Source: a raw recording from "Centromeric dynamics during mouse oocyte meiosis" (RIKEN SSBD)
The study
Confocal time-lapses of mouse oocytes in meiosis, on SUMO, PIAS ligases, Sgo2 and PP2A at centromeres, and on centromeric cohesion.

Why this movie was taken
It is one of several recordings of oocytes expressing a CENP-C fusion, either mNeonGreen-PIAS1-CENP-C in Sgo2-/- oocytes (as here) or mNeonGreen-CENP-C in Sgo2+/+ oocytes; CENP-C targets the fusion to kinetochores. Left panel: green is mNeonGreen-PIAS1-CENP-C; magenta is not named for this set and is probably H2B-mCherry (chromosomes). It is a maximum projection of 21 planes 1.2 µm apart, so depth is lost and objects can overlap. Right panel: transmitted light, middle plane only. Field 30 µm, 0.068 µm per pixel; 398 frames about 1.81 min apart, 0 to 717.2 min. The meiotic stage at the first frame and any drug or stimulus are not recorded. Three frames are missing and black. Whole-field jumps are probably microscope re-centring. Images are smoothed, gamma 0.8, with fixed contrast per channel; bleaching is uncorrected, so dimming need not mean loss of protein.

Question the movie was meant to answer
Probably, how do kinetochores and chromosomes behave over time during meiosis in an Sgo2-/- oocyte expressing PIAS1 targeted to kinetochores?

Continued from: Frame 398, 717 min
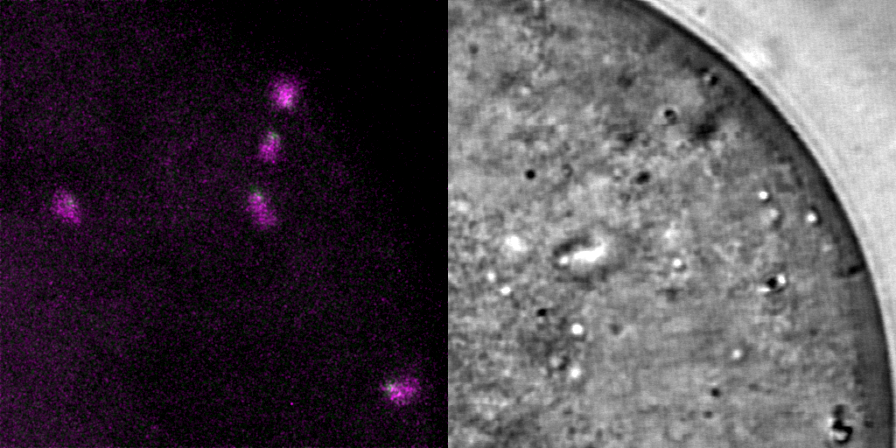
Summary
Kinetochores attach chromosomes to spindle microtubules, while Rec8 cohesin holds chromosomes together until separase cuts it. Arm cohesin is normally lost at anaphase I, and Sgo2-PP2A protects centromeric cohesin so that sisters stay paired until meiosis II. Here, roughly 20 bivalents with PIAS1-CENP-C at opposite ends gathered into a belt (by about 51 min) and swung with the presumed spindle axis; from about 100 min the spindle probably tilted toward the viewer, so plate tightness could not be judged. Anaphase I probably began between 168 and 172 min. Homologs separated by 179 to 186 min, many with sister foci still paired, and a cortical boundary lay between the sets by 191 min. The retained chromosomes stayed condensed as a curved shell until 253 min, then loosened abruptly by 257 to 262 min. Thereafter, compact bodies, many probably single chromatids, changed places around a granule-free zone, and some strayed near the cortex. No metaphase II plate, anaphase II or nucleus was seen in the oocyte by 717 min. Later changes in number mostly reflect chromosomes leaving the imaged volume.

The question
The movie answers this partly. Kinetochores carrying tethered PIAS1 supported homolog separation in anaphase I (172 to 202 min), but the retained chromosomes, once loosened (257 to 276 min), never aligned (to 717 min). Isolated rods with one focus suggest that at least some sisters had separated without anaphase II; the body count, about 25 at 352 min, is too close to 20 dyads to add much. In a companion Sgo2+/+ oocyte with mNeonGreen-CENP-C, the retained chromosomes also loosened, roughly 100 min after anaphase I, but regathered within about another 100 min. Two other Sgo2-/- oocytes with tethered PIAS1 scattered without visibly regathering before their chromosomes largely left view. Tethered PIAS1 therefore probably did not restore cohesion protection. Sgo2 loss also impairs congression and bi-orientation in meiosis I by itself [PMC3816256], and cohesin and microtubules are unlabelled. Without Sgo2-/- oocytes lacking the tether, or Sgo2+/+ oocytes carrying it, PIAS1's effect cannot be isolated.

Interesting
First, the abrupt loosening came about 85 min after anaphase I, close to normal: other mouse oocytes take about 80 min to reach prometaphase II, when clustered chromosomes individualize [PMC6680117]. The timing therefore probably reflects exit from interkinesis, with clustering hiding any sisters already cut; the defect appears only as failure to regather. I am fairly sure of the timing, less of when cohesion was lost. Rec8 staining on chromosome spreads before and after 257 min would test it.

Second, many apparent single chromatids point PIAS1-CENP-C toward the cleared zone (352 to 443 min), suggesting continued microtubule attachment without biorientation. Confidence is moderate; arm ejection could contribute. Labelled tubulin and cold-stable fibre assays would test this.

Third, chromosomes stray over 20 µm from the group and stand in a row near the cortex (468 to 518 min). Actin flow may carry them, and their Ran-GTP could induce local actin caps, but the smooth band beneath the membrane appeared with a shift of view and is no evidence for this. Confidence is low. Labelled actin, with Arp2/3 or Ran inhibition, would separate these possibilities.

